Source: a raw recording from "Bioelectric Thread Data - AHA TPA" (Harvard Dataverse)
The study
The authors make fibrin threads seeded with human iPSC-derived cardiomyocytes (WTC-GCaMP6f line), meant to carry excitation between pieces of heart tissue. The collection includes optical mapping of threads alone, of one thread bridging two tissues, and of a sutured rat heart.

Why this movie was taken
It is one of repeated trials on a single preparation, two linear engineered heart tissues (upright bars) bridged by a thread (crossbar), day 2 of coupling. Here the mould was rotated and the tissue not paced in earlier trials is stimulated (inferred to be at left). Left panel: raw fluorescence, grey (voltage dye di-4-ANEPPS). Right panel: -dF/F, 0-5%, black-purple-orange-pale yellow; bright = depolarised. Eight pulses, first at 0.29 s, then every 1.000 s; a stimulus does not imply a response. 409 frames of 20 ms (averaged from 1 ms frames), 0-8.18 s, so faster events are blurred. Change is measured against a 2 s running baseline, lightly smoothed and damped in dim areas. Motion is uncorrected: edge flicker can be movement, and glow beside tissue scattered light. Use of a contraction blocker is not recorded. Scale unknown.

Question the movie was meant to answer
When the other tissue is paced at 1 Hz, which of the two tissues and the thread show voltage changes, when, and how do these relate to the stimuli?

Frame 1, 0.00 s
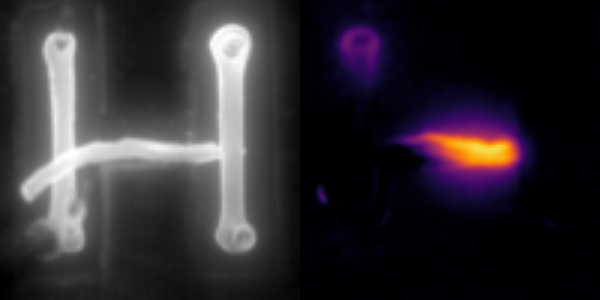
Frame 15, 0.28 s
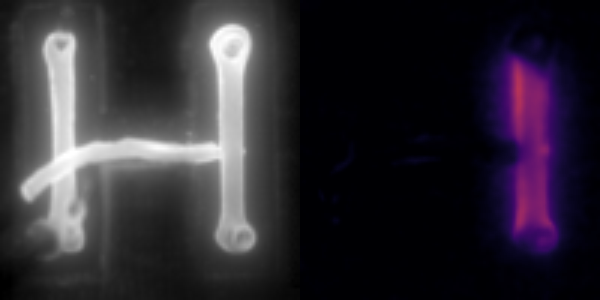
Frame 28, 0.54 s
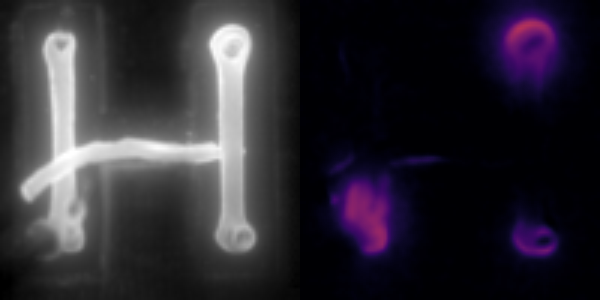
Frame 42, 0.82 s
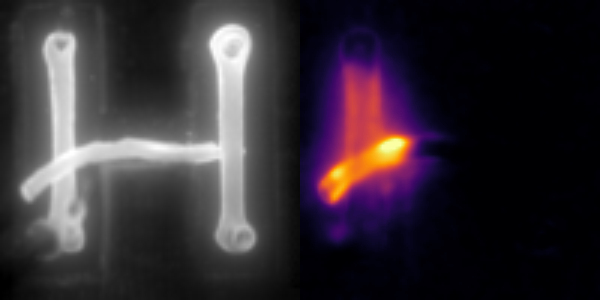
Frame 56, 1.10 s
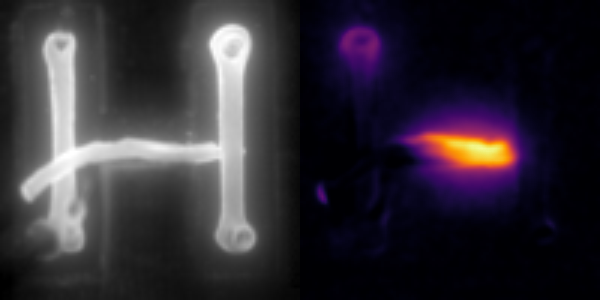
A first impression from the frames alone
Recovery time before each pulse predicts its lag, with a sharp failure edge near 0.75 s. Using the noted onsets, recovery time (previous left lower-end onset to next pulse) pairs with the next lag as follows: 1.74 s gives 0.12 s, 0.88 gives 0.20, 0.81 gives 0.22, 0.80 gives 0.24, 0.78 gives 0.26, 0.76 gives 0.32, and 0.74 gives no beat. The lag rises without exception and steepens just before failure. This is a recovery curve for excitability at a poorly captured site, obtained from one trial. A slow clock of fixed period would also make lag rise as recovery falls, but its lag would grow by a constant step. Here the steps are about 0.08, 0.03, 0.04, 0.04 and 0.08 s, and the clock would not explain the drop or the short-lag restart. Timing is good to about one or two 20 ms frames, so the overall shape is firmer than any single point.

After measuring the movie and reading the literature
Paced heart tissue answers later, then skips
When a lab-grown strip of human heart tissue was paced once a second, in two of four such recordings of one preparation its visible end answered successive pulses later and later until it missed one and then restarted promptly, a long-known heart rhythm pattern whose cause here was not tested.

What could not be tested comes first. Whether recovery time itself sets the delay needs single premature pulses at known strength; the files hold none, and strength is not recorded. The test that could be run did not favour it: over 10 timed beats in two trials, position since the last miss predicts lag as well as recovery does (0.79 against -0.78).

What is seen is firm. Two engineered human heart tissues joined by a seeded thread were paced on the left. In 053 the left lower end answers with growing delay, misses pulse 4, restarts promptly and lengthens again: lag is 0.116 s after a long rest, 0.309 s at 0.769 s of recovery, and the pulse at 0.742 s fails. The pattern occurs in 2 of 4 1 Hz trials, with 4 of 32 pulses missed. After 4 of 4 misses raw fluorescence changes by 0.11% or less, against 2.0-2.3% after captured pulses. Frame averaging and the running baseline did not produce it: simulation gives the same shift for every beat, and raw traces give the same lags.

Two of the reader's claims are too strong. One step of five in 053 is inverted. The edge near 0.75 s belongs to this trial: 052 misses at 0.769 s, 054 and 055 capture 16 of 16 with a fixed 0.11 s lag, and 056 captures 12 of 12 after about 0.45 s. Also, recovery after a captured beat at 1 Hz is 1 s minus the previous lag, so the curve is mostly a return map.

Where the delay arises is partly known. It grows at or before the visible lower end; in 053 lag varies 193 ms, bar transit 21 ms and each thread segment under 20 ms. Total transit to the right end does vary, by 95 ms. Latency under the electrode and slow conduction from an unseen capture point remain open. Misses come about 0.4 s after local repolarisation (APD80 0.32-0.38 s), which suggests, without proving, excitability that recovers more slowly than voltage. A free-running pacemaker is unlikely.

This is Wenckebach periodicity. The nearest paper opened, PMC10154624, maps the same growing upstream delay and dropped beat in the rabbit AV node; only the setting is new. One practical point: in 052 and 053 every captured left beat with enough recording left reached the thread and the right end (11 of 11), so their missing right-hand beats reflect missed capture, not thread failure. This does not extend to 056, where the thread showed fewer beats (10) than the left end (12).

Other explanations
1. Slow conduction from an unseen or out-of-focus capture point, instead of latency under the electrode. About 45% as the place of the delay; not separable. For: even rested beats take 0.11 s to reach the visible end; the earliest area shifts left on long-lag beats in the 8 beats mapped (coarse). Against: no visible local response after 4 of 4 misses, though the nub is dim.

2. Beat position or accumulating fatigue since the pause. About 20%. For: equal rank correlation (+0.79); similar lags at matched positions in 053 (0.189/0.186, 0.218/0.231, 0.258/0.309); lags slightly longer late in a trial. Against: position does not transfer either, as 052 misses at position 3 (position inferred for its first group) while 053 captures there.

3. Drift in excitability or contact between trials, about 40% as the reason curves differ. For: file order runs from worst (052) to perfect (054, 055).

4. Independent slow pacemaker. About 3%. Against: intervals of 1.03-1.08 s then 1.86 s, not double; 28 of 28 following in 054-056; in 034 this tissue (identified by the overhanging thread end) has a 3.19 s gap with no own beat.

5. Processing artefact. Under 2%. Simulated 20 ms averaging, 2 s baseline and 8-bit steps shift every onset by the same 9 ms with under 1 ms scatter (200 runs), and raw traces agree. No duplicate frames.

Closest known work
Nearest opened: PMC10154624 (passages), optical mapping of rabbit AV node. Same: growing delay then a dropped beat, delay mostly at one upstream step (20-89 ms) with the next stretch stable (20-23 ms). Differs: natural AV node under rapid atrial pacing. Left as new: only the setting, a paced end of human engineered tissue, in 2 trials of one preparation.
PMC3590574 (passages): strength-interval curves; threshold falls as the interval lengthens. Fits the between-trial shift if strength rose. Differs: no Wenckebach run in the passages read.
PMC6121112 (passages): model of slow recovery of excitability and post-repolarisation refractoriness in fibrillation; same concept, different setting.
PMC12900431 (passages): hiPSC-cardiomyocyte spheroids as paced oscillators with locking zones; here the tissue is driven, not shown to oscillate.
From memory only, not found or opened: Delmar, Michaels and Jalife 1989, slow recovery of excitability and Wenckebach in single guinea pig ventricular myocytes, probably the closest precedent.

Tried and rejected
- Label-based frame time: rejected, makes false lag growth in steady trials.
- Averaging and baseline as the source of the trend: rejected by simulation and raw traces.
- Local response after misses: none at the lower end in 4 of 4; slow 0.2-0.3% drift in a neighbouring ROI noted.
- One shared curve for 052 and 053: they do not overlay.
- Recovery against beat position: not separable.
- "Downstream is constant" was narrowed: left bar and thread segments are nearly so, but total transit varies 95 ms.
- Side-nub ROI: noisy and inconsistent, not used.
- Entry-point maps: too coarse.
- Bright spot at left from about 6.7 s: outside the main timing ROI, seen in a check, not analysed.
- 041 and 032 not opened (limit of 5).

